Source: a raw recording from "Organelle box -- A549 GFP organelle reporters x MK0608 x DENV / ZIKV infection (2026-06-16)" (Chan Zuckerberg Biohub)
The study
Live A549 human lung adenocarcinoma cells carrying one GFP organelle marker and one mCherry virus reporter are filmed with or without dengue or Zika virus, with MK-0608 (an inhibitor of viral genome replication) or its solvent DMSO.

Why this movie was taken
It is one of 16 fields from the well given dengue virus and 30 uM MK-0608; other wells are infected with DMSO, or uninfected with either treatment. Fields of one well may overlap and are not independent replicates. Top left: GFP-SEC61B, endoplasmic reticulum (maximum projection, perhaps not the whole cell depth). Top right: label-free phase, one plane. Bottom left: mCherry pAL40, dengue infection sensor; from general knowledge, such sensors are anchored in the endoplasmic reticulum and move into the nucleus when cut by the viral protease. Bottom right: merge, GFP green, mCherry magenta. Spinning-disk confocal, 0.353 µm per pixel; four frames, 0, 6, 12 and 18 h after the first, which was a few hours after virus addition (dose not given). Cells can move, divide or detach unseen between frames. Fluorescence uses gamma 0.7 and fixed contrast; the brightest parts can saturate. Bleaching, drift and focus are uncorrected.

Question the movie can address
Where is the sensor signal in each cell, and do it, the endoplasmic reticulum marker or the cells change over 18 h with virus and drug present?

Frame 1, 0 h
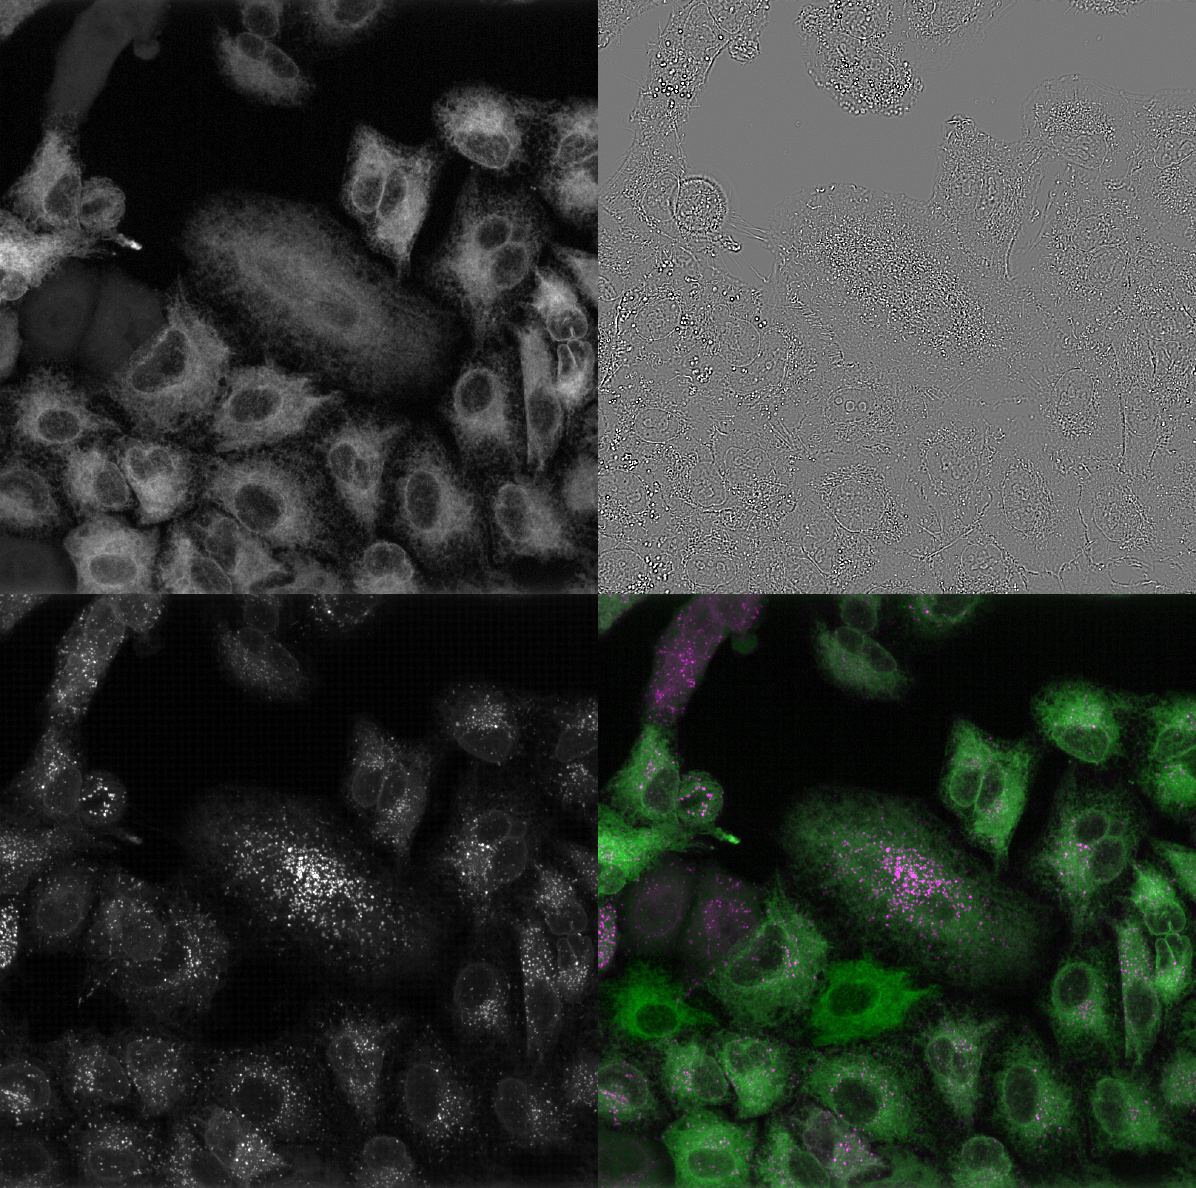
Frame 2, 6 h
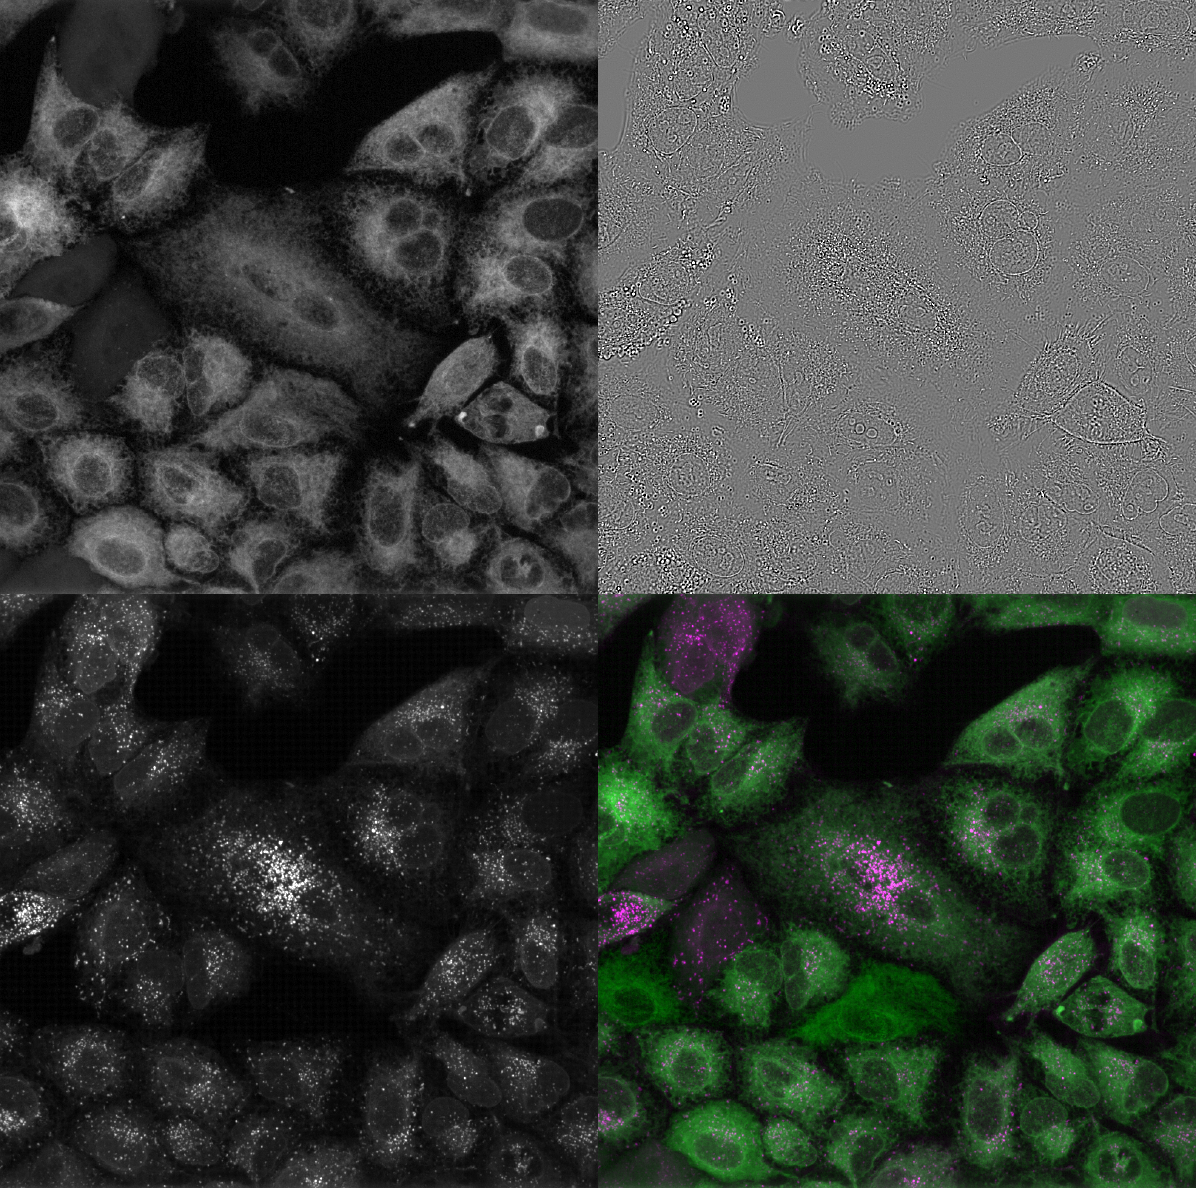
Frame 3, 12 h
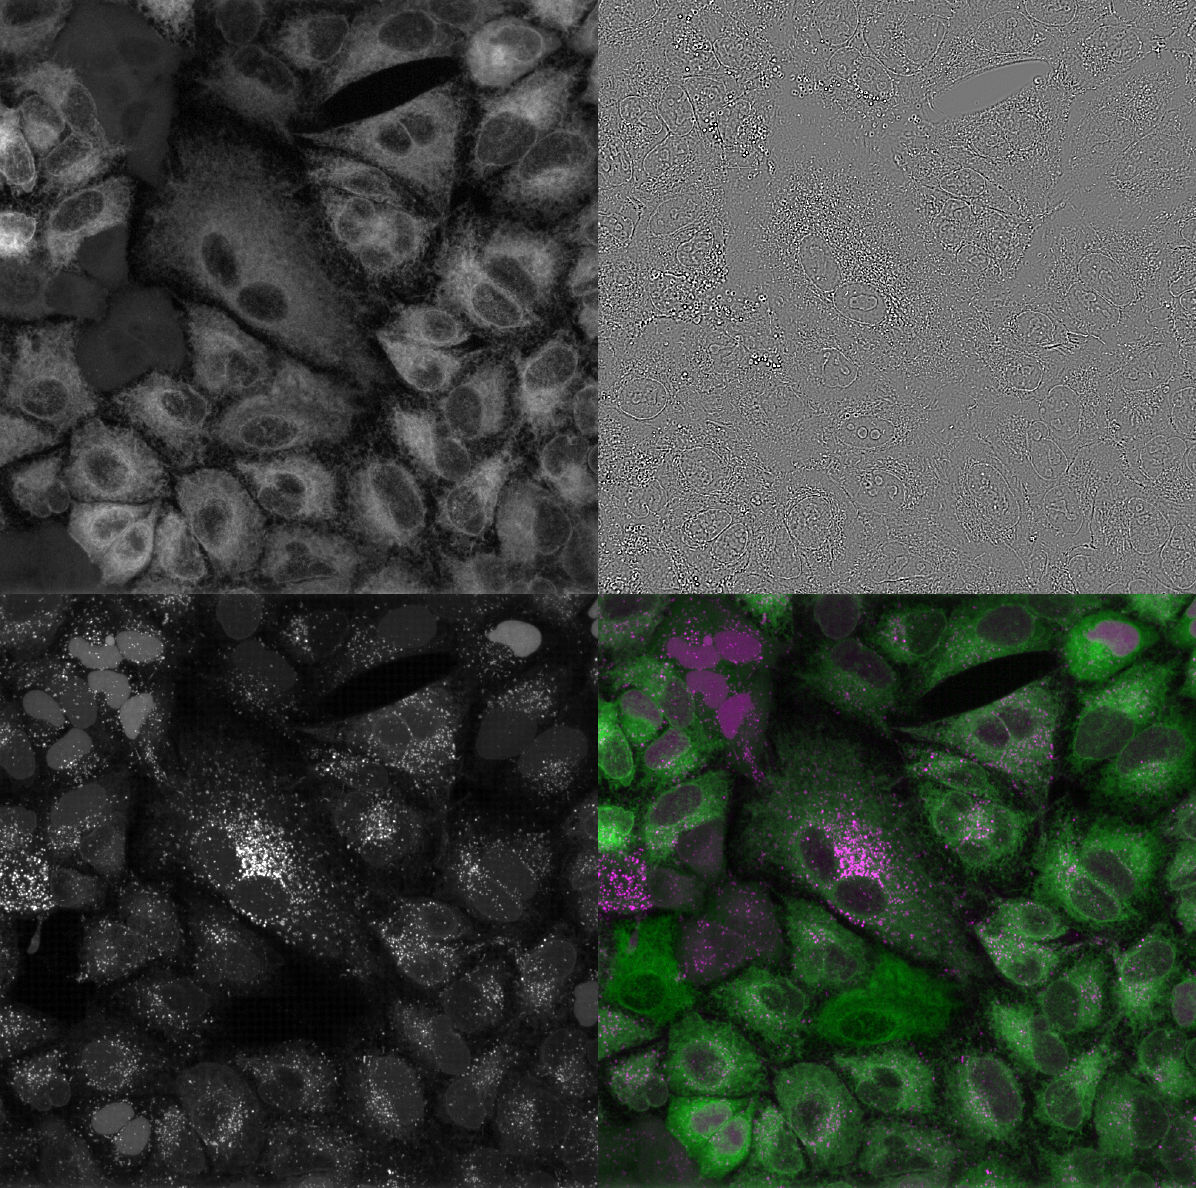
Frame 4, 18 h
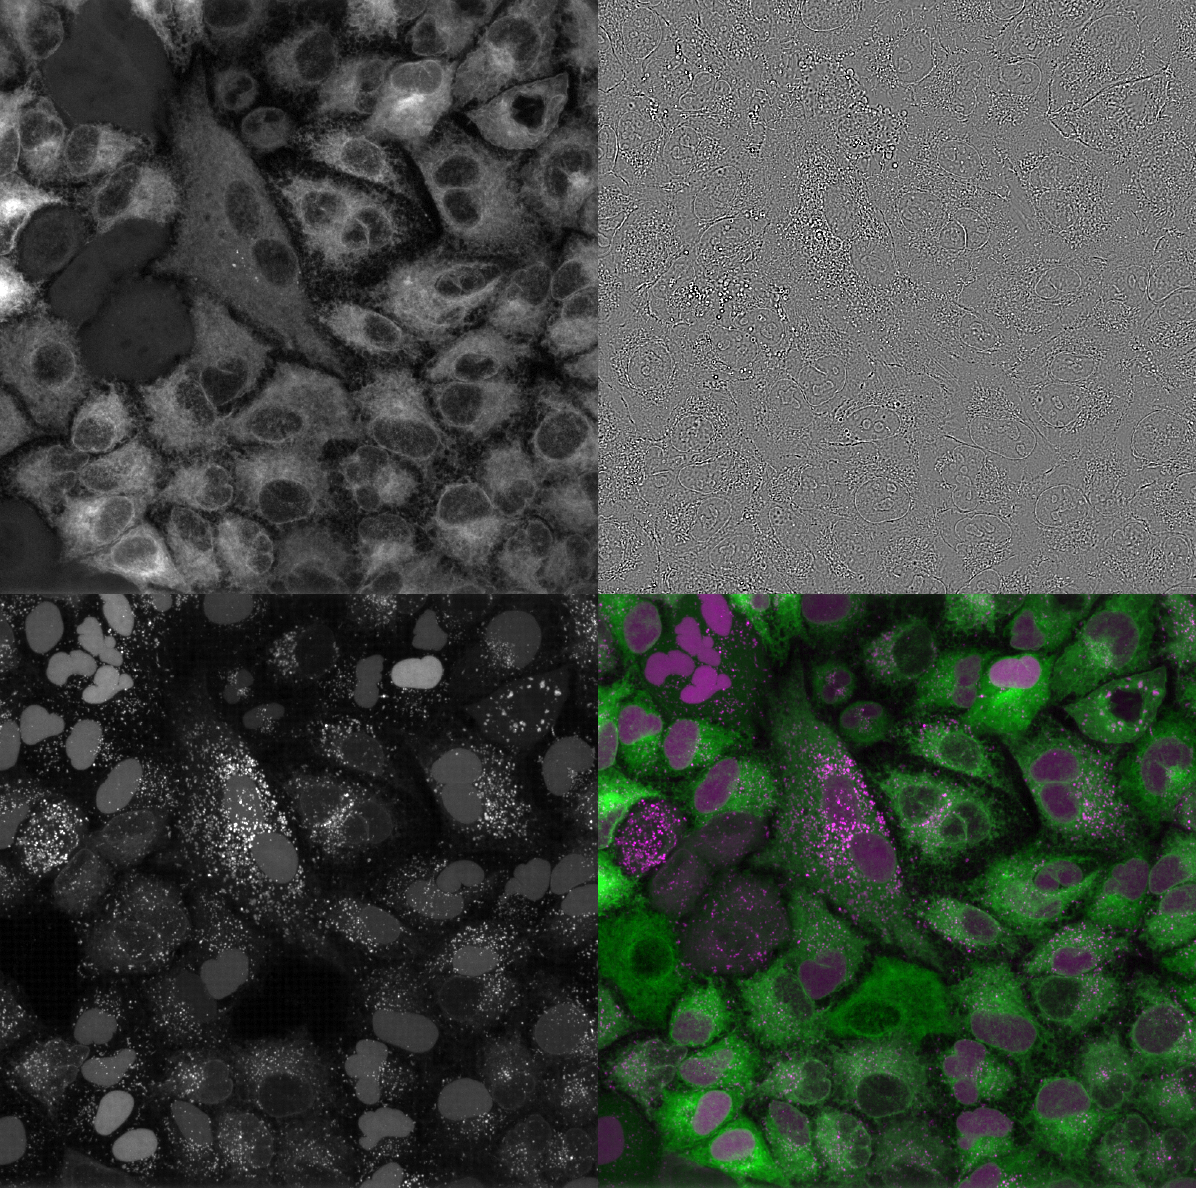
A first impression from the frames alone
Sensor release and ER compaction come apart when MK-0608 is present. About two thirds of readable nuclei are filled at 18 h, but most of those cells keep a reticular ER and only about two compact SEC61B masses are seen. The earlier notes record about 40 such masses per vehicle-treated dengue field. Protease activity enough to cut the sensor may therefore fall below what remodels the ER, or compaction may need genome replication itself. A simple lag is a strong rival, because these cells became positive later.

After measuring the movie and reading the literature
Drug-treated dengue cells trip sensor, spare ER
In one well of dengue-infected cells given a drug that blocks viral genome copying, many nuclei filled with the virus sensor by 18 hours, but only 6 of 86 measured sensor-filled nuclei sat beside a dense clump of endoplasmic reticulum, against 36 of 74 in an untreated infected well six hours earlier; whether this is a block or a longer delay is not settled.

What could not be tested comes first. Aligning each cell to its own filling time, which would separate a block from a delay, failed its null test in the main field and in vehicle 6-12 h. There is one well per condition, no viral protein or RNA stain, and filming stops at 18 h.

What is seen is clear. Dengue normally gathers ER into dense perinuclear masses while its protease frees the sensor into nuclei. In the two vehicle fields, 36 of 74 sensor-filled nuclei had a strong ER mass beside them at 12 h and 43 of 77 at 18 h. In three drug fields at 18 h the count is 6 of 86. With nuclear sensor roughly matched, ER peak over local median is 2.7 with drug (n=44) and 5.4 without (n=40). Shuffled crops agree: 1 of 24 linked drug cells against 16 of 23 newly filled vehicle cells, scored by one reader who had seen the fields. One uninfected, drug-treated field shows neither response above background.

Could processing produce this? GFP is a maximum projection that may miss depth, so a thicker, rounder cell can look denser, and without z-stacks some contribution cannot be excluded. All wells share the same projection and contrast; saturation lowers vehicle peaks and so works against the difference. Dark GFP-negative cells were a real bias and were removed. Only 3 of 16 drug and 2 of 16 vehicle fields were examined.

Is it only a lag? Drug cells had six hours more since virus addition than the vehicle cells they are compared with. In D1_0, 31 filled objects at 12 h preceded only 8 masses at 18 h. But the evidence that vehicle cells compact within six hours of filling is clear in one field of two, and D1_0 is beginning to compact (strict masses 0 to 5). Linked drug cells also have a somewhat higher ER peak than newly filled ones. A longer lag remains open.

The cause is inferred. The sensor integrates past cutting and scarcely predicts ER state within these fields, whereas remodelling probably needs bulk membrane-active viral protein. Published replication-independent ER clustering and vesicle packets (PMC10754076, PMC6508626) disfavour an absolute need for RNA synthesis, which was the reader's stronger alternative.

No paper accompanies the record. The nearest, FlavER (PMC9640912), reports reporter and ER signal rising together in untreated dengue. Their separation under a polymerase inhibitor is what is left as new, within ten searches of open papers. In practice, a sensor-positive cell under this drug should not be assumed to have a remodelled ER.

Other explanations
1. Lag (about 25%). Not excluded. For: drug cells fill later; D1_0 strict masses rise 0 to 5 between 12 and 18 h; linked drug cells have a higher ER peak than newly filled ones (453 against 372, nominal p 0.014), though ratio does not differ (2.73, 2.58, p 0.63) and in the level-matched bin neither differs (p 0.39, 0.32). Against: compared with vehicle at 12 h the drug cells had 6 h more since virus addition; D1_0 had 31 filled at 12 h but 8 medium masses at 18 h, and D1_15 12 then 1. The argument that vehicle compaction follows filling within 6 h holds clearly in only 1 of 2 vehicle fields: C1_13 32 masses at 12 h against 16 filled at 6 h; C1_6 22 against 15, which vanishes after subtracting its 6 masses at 0 h or at the strict threshold (14). Missed dim or merged nuclei weaken it further.

2. Compaction needs RNA replication itself (about 8%). Fits; replication-independent ER clustering in print argues against it as a general rule.

3. Well, dose or imaging difference (about 7%). Not excluded: one well per arm.

4. MK-0608 acts on host ER or cell shape (about 3%). Uninfected + drug ER looks reticular, but this does not test an effect on virus-driven compaction.

5. Filling is not viral cleavage (about 2%). No filling above background in the one uninfected + drug field.

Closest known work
Nearest: PMC9640912 (FlavER; opened). Same: protease-released nuclear reporter and ER marker together in live dengue-infected cells; they rise together (positive correlation, 14 infected cells). Differs: U2OS, luminal KDEL marker, no replication inhibitor in the passages read. Left as new: the two come apart under a polymerase inhibitor.

PMC10754076 (opened): flaviviruses, mainly Zika, gather ER into perinuclear compartments in step with viral RNA; ZIKV NS1-4B alone clusters ER; bortezomib and a fatty acid synthase inhibitor reduce it. Differs: no protease sensor and no polymerase inhibitor in the passages read.

PMC6508626 (opened): dengue vesicle packets without RNA replication, by electron microscopy. Differs: other readout.

PMC11271582 (opened): NS4B inhibitors block new vesicle packets. Differs: other target and readout.

PMC4862633 (not opened; search opening): 7-deaza-2'-C-methyladenosine inhibits Zika; no ER readout in that text.

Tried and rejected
First segmentation took puncta clusters for nuclei, including in uninfected cells; replaced.
Linking cells over 6 h: links against flipped-image nulls were main 5 v 3-6, C1_6 6-12 h 9 v 4-9, C1_13 6-12 h 8 v 6-8 (no better than chance); D1_0 18 v 10-12, D1_15 11 v 3-5, vehicle 12-18 h 33 v 16-20 and 30 v 12-20. 'Linked' and 'newly filled' are therefore approximate. Main has only 2 usable linked cells. In vehicle 12 h, linked cells were not more compact than newly filled ones (strong 5/15 against 27/52), opposite to a simple timing model or a sign of bad links.
Loose mass thresholds rejected: uninfected field reaches 21.
Even in vehicle at 18 h only 43 of 77 filled objects meet the strong criterion, so compaction is not universal without drug.
Field-level GFP p99.5/median agrees: vehicle 6.1-6.9 at 12-18 h; drug 3.4-4.4; uninfected 3.7; main and D1_0 rise slightly by 18 h (4.30, 4.42) from 3.9.
Sixth movie (D1_9) refused. No calls left for further tests at this revision.

